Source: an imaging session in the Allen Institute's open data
# VIP interneurons slowly take on the pattern of a repeated picture

VIP interneurons are best known for broad messages: the animal is running, something is new, an expected event has failed to arrive. In this mouse they also carried a specific one. When a photograph was flashed again and again, the calcium signals of VIP cells in four visual areas settled over about five seconds into a pattern particular to that photograph. Once established, the pattern lasted through the blank gaps between flashes and identified which of eight pictures was repeating 85% of the time.

Two other things stood out. In primary visual cortex, the cells' response to a missing flash doubled within one unrewarded hour, which it did not do in two equally responsive higher areas. And when the mouse took its only long rest, nearly the whole population fell silent, although the pictures kept coming.

## The cells and the experiment

VIP cells are a small class of inhibitory neurons, named for the vasoactive intestinal peptide they make. Other work has shown that they mainly inhibit somatostatin interneurons, which in turn inhibit excitatory pyramidal cells. Active VIP cells can therefore release the local circuit from inhibition. Somatostatin cells inhibit them back, so the two classes compete. In primary visual cortex, VIP cells favour weak, low-contrast stimuli and are suppressed by strong ones (Millman and colleagues, eLife, 2020).

This Allen Institute session followed 67 VIP cells simultaneously in a seven-month-old female mouse, using two-photon imaging of the calcium indicator GCaMP6f. There were 25 cells in primary visual cortex (V1) and 42 in three higher areas: 16 lateromedial (LM), 15 anterolateral (AL) and 11 anteromedial (AM). Nearly all lay 171 to 191 micrometres deep, in layer 2/3. Three LM cells lay at 289 micrometres.

The mouse had been trained to lick for water when a repeating picture changed. On this day the spout was withdrawn and she only watched. The eight pictures were not her training set, and she had met this set in just two earlier sessions. Each flash lasted a quarter of a second and was followed by half a second of grey. A picture typically repeated 12 times before another replaced it. The hour held 358 changes and 194 omitted flashes. Five minutes of steady grey came before and after, and ten showings of a 30-second film ended the session.

She ran for 96% of the hour, typically at 33 cm/s, and covered 1.1 km. Almost everything below therefore describes the cortex of a running animal. Activity is given as the percentage by which a cell's fluorescence exceeded its quiet baseline, and differences are in percentage points.

## Each picture sets its own pattern of sustained activity

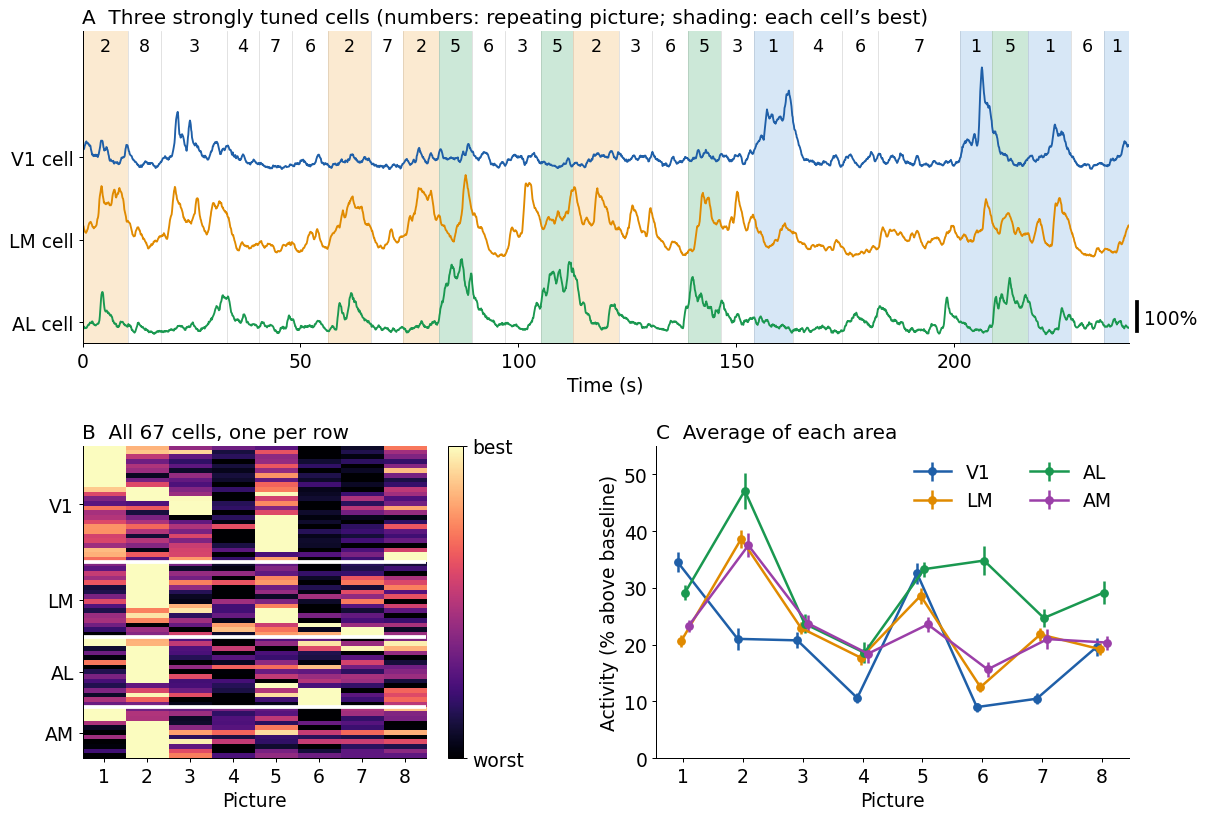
The example cells in panel A rose for many seconds while certain pictures repeated and stayed low during others. They are among the clearest, but the property was almost universal. From the fifth flash of a picture onward, 66 of the 67 cells depended on picture identity more than chance allows. The average cell stood 45% above baseline for its best picture and 10% for its worst, with best and worst chosen from separate presentations. Picture identity explained a fifth of the typical cell's variation from one series of flashes to the next, and 61% in the most faithful cell.

Over those same repeats, the cells together identified the picture from a single flash and its following gap 85% of the time, where guessing gives 12.5%. They did nearly as well, 82%, in the second half of the gap alone, when the screen was blank. Lingering calcium helps to bridge that gap, but most cells were not merely fading after each flash. Thirty-eight of them climbed during the gap and 15 declined. This climb is the known behaviour of VIP cells with familiar pictures, whereas new pictures drive them directly (Garrett and colleagues, eLife, 2020). By their third session these pictures seem largely to have been treated as familiar.

The pattern was not a by-product of behaviour. Running, pupil size, gaze and brain movement together identified the picture only 16% of the time, and all 66 cells stayed selective once these were allowed for. Nor did it leak in from surrounding tissue, where the differences between pictures were a tenth as large.

Earlier work on this task found that VIP activity during omissions carries no information about the preceding picture (as summarised by Najafi and colleagues, iScience, 2025). Here the cells still identified it 56% of the time late in an omission, helped by lingering calcium. One possible reason for the difference is that the pattern is slow. With slow changes flattened, as is standard for these recordings, identification during ordinary repeats falls from 85% to 45%.

The probable mechanism is a balance. Each picture recruits its own set of pyramidal and somatostatin cells, and so gives each VIP cell a different mix of excitation and inhibition. In V1, much of this may be selective suppression, because 22 of the 25 cells were more active on a steady grey screen than during even their best picture.

## The pattern builds with repetition, most slowly in LM

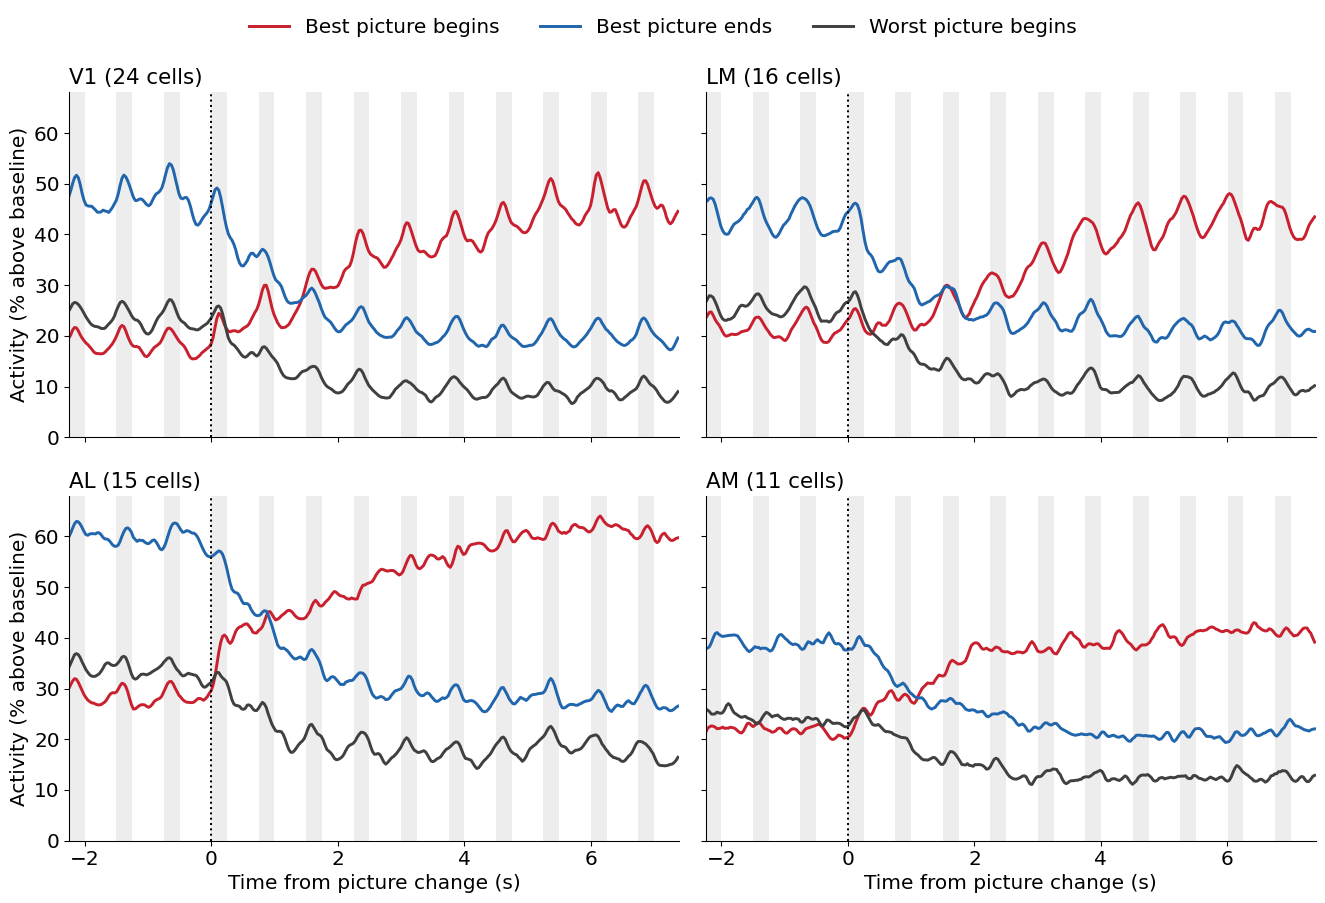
Most sensory neurons respond best to the first presentation and then adapt. With their best picture, these cells did the reverse. The average cell went from 28% above baseline at the first flash to 47% at the seventh to tenth, and 60 of the 66 selective cells rose. With their worst picture they sank, so activity averaged over all pictures did not grow. The pattern lagged behind the screen. Over the first flash of a new picture and its gap, it still indicated the old picture 68% of the time and the new one only 13%. The two were tied at the second flash, and the new picture reached 76% by the fifth.

Calcium accumulates and clears slowly, which explains part of this lag. Beneath the remains of the old pattern, the step in activity at the first flash already identified the new picture about half the time. Simple accumulation, however, should make the rise and the fall equally slow. When the best picture ended, cells in every area fell halfway in about one second. When it began, LM cells needed about 2.5 seconds to rise halfway, V1 cells 1.6 seconds and AM cells 1.3 seconds. AL cells jumped nearly halfway at the first flash and then crept up. Estimated firing rose two- to threefold across repeats in LM and doubled in V1.

Some of this asymmetry was not specific to the picture. Changes in general were followed by a dip of about 3 points, deepest at the third flash, which hastens a fall and delays a rise. With the dip allowed for, V1 cells rose and fell at much the same pace, 1.4 against 1.2 seconds. Only LM cells remained reliably slower to rise, at about 2.4 against 1.2 seconds.

AL cells were the quickest to announce their best picture. Within half a second of its first flash they stood 11 points higher than after other changes, against 5 points in V1, 2 in AM and 1 in LM. A change as such gave little excitation. Only 12 cells responded more to changes than to repeats, eight of them in AL or AM, and no area's average response exceeded 3 points.

During a sustained high-contrast stimulus, VIP cells in V1 are known to grow more active while most somatostatin cells weaken (Heintz and colleagues, Nature Communications, 2022). The present cells, most clearly in LM, show a similar growth that is specific to the picture and carries across blank gaps. A reasonable guess is that the somatostatin cells driven by one picture tire with repetition and gradually release their VIP targets. A new picture would recruit fresh inhibition and end the release quickly.

## V1 and the higher areas have different favourites, and the favourites drift

The cells did not divide the eight pictures evenly among themselves, as panels B and C of the first figure show. In V1, 17 of the 24 selective cells preferred picture 1 or picture 5, and only three preferred picture 2. In the higher areas, 26 of 42 preferred picture 2. The picture profiles of two V1 cells correlated at 0.56 on average, against 0.16 between a V1 cell and a higher-area cell. Two higher-area cells were about as alike in different areas, at 0.28, as in the same one, at 0.33. The average profiles of LM and AM, on opposite sides of V1, were almost identical, with a correlation of 0.95. AL matched them at 0.64 to 0.70, and V1 matched the higher areas at only 0.25 to 0.43. Picture 2 also widened the pupil by about 2%, but 22 of the 42 cells still preferred it once behaviour was allowed for.

Shared favourites are expected if VIP cells pool input from many nearby neurons. The V1 patch probably reports on one small part of each picture, while higher areas, with larger receptive fields, respond to more of the same content. With one patch per area, a difference between areas cannot be separated from a difference in the part of the screen being viewed. Familiarity may contribute too, since pictures 4 and 7 are normally shared with the training set and only two cells preferred either.

Preferences persisted through the hour but were not fixed. The typical cell's profile correlated at 0.80 between the two half-hours, and 39 of 66 cells kept the same best picture, where about 45 would be expected without drift. Similarity fell with time, from 0.84 between adjacent quarters of the hour to 0.57 between the first and last. The patterns of the first quarter identified pictures in the next three with 85%, 73% and 68% accuracy. Part of the drift was shared, because picture 2 lost ground in all four areas. In AL it fell from 61% above baseline to 33%, while the other seven went on average from 33% to 27%. A general loss of signal would not hit one picture so much harder. The pupil's response to picture 2 also faded, so the mouse may still have been habituating to it.

## A missing flash releases the cells that prefer grey

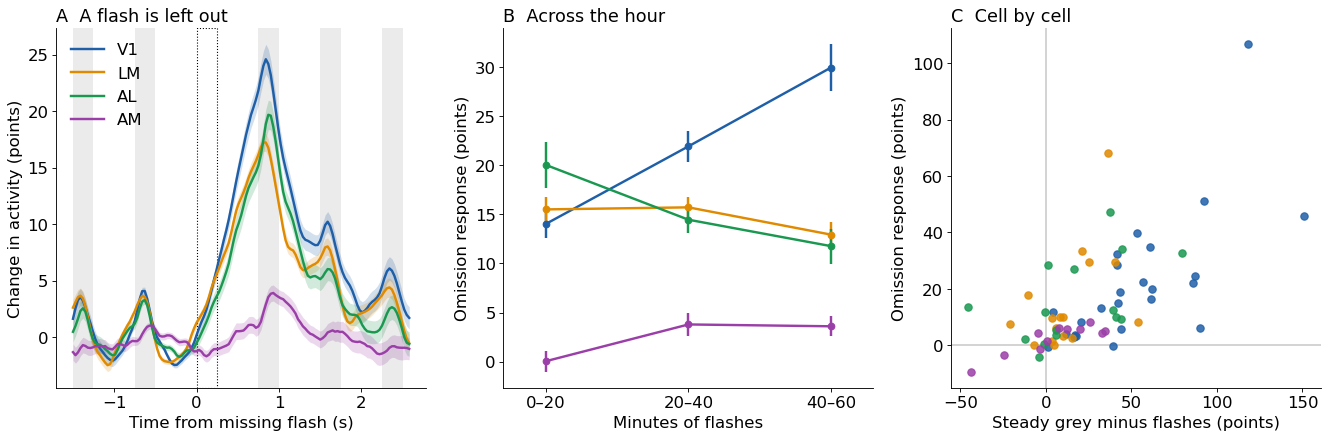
When a flash was omitted, 54 of the 67 cells rose above their usual course and kept climbing until the next flash cut them off (panel A). This well-known response averaged 21 points in V1, 15 in LM and 16 in AL. In AM it was only 2 points, although AM cells were well able to signal: their best and worst pictures differed by 27 points.

The response looked largely like an escape from suppression. All 25 V1 cells were more active in the five minutes of grey after the flashes than in the five minutes before the flashes ended, averaging 63% against 18%. Across all areas, the more a cell preferred steady grey to flashes, the larger its omission response, with a rank correlation of 0.64 (panel C). The relation had the same direction within each area. This agrees with electrical recordings in which visual cortical neurons simply continue their ramp through an omission (Nitzan and Buzsáki, Science Advances, 2025).

In V1 and LM the ramp was added on top of the picture pattern, and was about the same size whether the missing picture was a cell's best or its worst. In AL it was 7 points for the best picture and 20 for the worst, and AM showed a similar difference. That fits the idea that the best picture actively excites AL and AM cells, so that omitting it removes excitation as well as inhibition.

The mouse also reacted to omissions, slowing by 2.7 cm/s, whereas picture changes barely altered her pace. The slowing did not cause the neural response. V1 cells rose by 23 points on the 54 omissions without any slowing and by 21 on the rest. Gaze shifts were no more common than usual, following about 3% of both omissions and ordinary flashes.

## The omission response doubles in V1 over the hour

The balance between areas reversed during the hour (panel B). In successive 20-minute periods, the V1 omission response grew from 14 to 22 to 30 points. Fifteen of the 25 V1 cells increased reliably and one decreased. LM changed little. Over the same omissions, AL fell from 20 to 14 to 12 points. That decline was part of a general fading in AL, where activity during ordinary flashes and the differences between pictures both shrank by nearly a third.

The V1 cells were not simply becoming brighter or more active. Their resting fluorescence fell by a few per cent, and their average activity during ordinary flashes slipped from 21% to 18%. About four-fifths of the growth remained after allowing for running and pupil size. The mouse's own reaction went the other way, as her slowing faded from 4.0 to 1.6 cm/s.

Nor did the V1 cells' preference for steady grey clearly double. Over the two minutes on either side of the switch between grey and flashes, it was 50 points at the start of the hour and 54 at the end. What may have changed is how quickly they escaped once a flash failed to come. Since ramping is known to accompany familiarity, one guess is that V1 was still becoming familiar with these pictures, without any reward. Slow adaptation to an hour of flashing could look the same, and neither idea explains why LM and AL did not follow.

## The cells follow arousal more closely than running speed

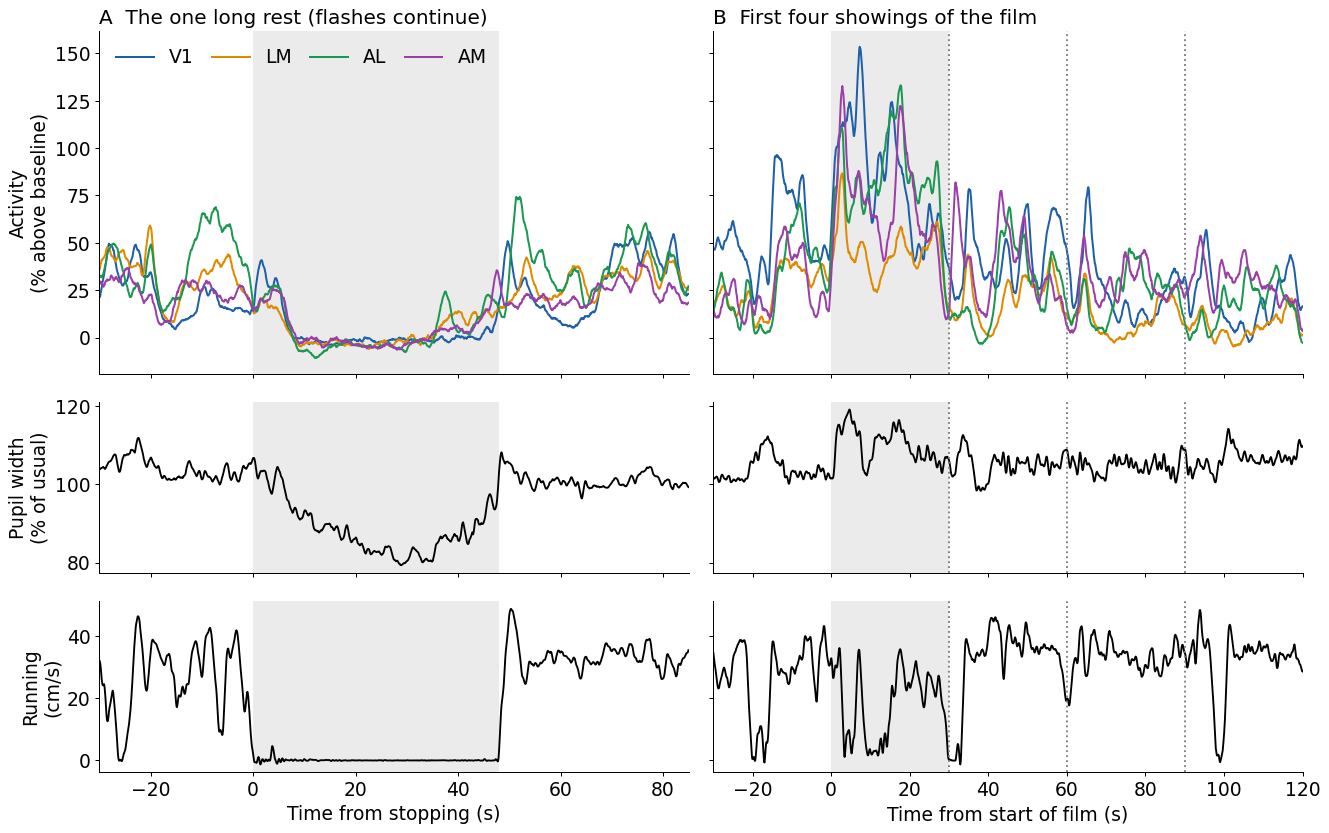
While the mouse ran, going faster did little for the population, because weak effects of opposite sign cancelled. About a dozen cells, mostly in V1, increased with speed, and 18 decreased, all of them outside V1. Pupil size, an index of arousal, gave a far more uniform answer once slow drift across the hour was set aside. Sixty-one cells were more active when the pupil was wider, and none was reliably less active. The link was weak in single cells, with a typical correlation of 0.14, but reached 0.40 for the population.

About 13 minutes into the flashes, the mouse stopped for 48 seconds (panel A). The cells stayed active for roughly six seconds after she halted. Then, as the pupil narrowed on its way to about 80% of its usual width, all four areas shut down together. Average activity fell from its running level of 24% to baseline, lower than in any other equally long stretch of the hour. The 25 cells whose best picture appeared during the shutdown stayed below 10% on average, against their usual 43%. Cells in the higher areas began to recover about ten seconds before she ran again, just as the pupil began to widen.

The omission response depended on state as well. It averaged zero on the eight omissions that found the mouse nearly still, against 16 points on the others. Six of those eight fell outside the long rest, mostly with the pupil wide, so movement itself may also matter.

These observations rest on one long pause and a few short ones. They suggest that an active state permits VIP cells to fire, and that vision then decides which of them do. Acetylcholine and noradrenaline are likely carriers of that permission, since their release in cortex tracks the pupil (Reimer and colleagues, Nature Communications, 2016). Neither was measured here.

## The first showing of a film recruits most cells

The film separated VIP activity from running in the opposite direction (panel B). During its first showing, the mouse slowed to about half her usual speed and her pupil widened. The population rose to 73% above baseline from 38% in the preceding half-minute of grey, and 58 of the 67 cells took part. It fell to 33% on the second showing and averaged 16% over the remaining eight, well below its level on grey. Sixty-six cells were more active on the first showing than on those eight. Even AM, which had almost ignored omissions, reached 70%.

Pupil size alone does not explain the surge. The pupil averaged 110% of its usual width on the first showing and as much as 108% on later ones that evoked little activity. Once the surge had passed, the cells again reported visual content: 63 of them followed a repeatable time course through the film, with a typical correlation of 0.79 between averages of alternate showings.

The film is a routine part of these sessions, so it was probably new only to that day. Nor was its surge the largest, as the population stood at about 110% in the opening half-minute of the recording, with only grey on the screen. The film surge may be an alerting response to an abrupt change of scene, helped by visual inputs that had recovered during five minutes of grey.

## What this suggests about the circuit

In this one mouse, VIP activity had three ingredients. An active state appeared to determine whether the cells were available at all. The recent picture determined which cells were high and which low. A pause in the flashes then lifted most of them together, except in AM.

If these cells inhibit somatostatin cells as they do in other experiments, the disinhibition they supply is shaped by what the animal has been seeing for the last few seconds. It might sustain the responses of pyramidal cells that would otherwise adapt to a repeated picture, or provide a background against which a change stands out. Both are guesses, because only VIP cells were recorded and the mouse had no decision to make.

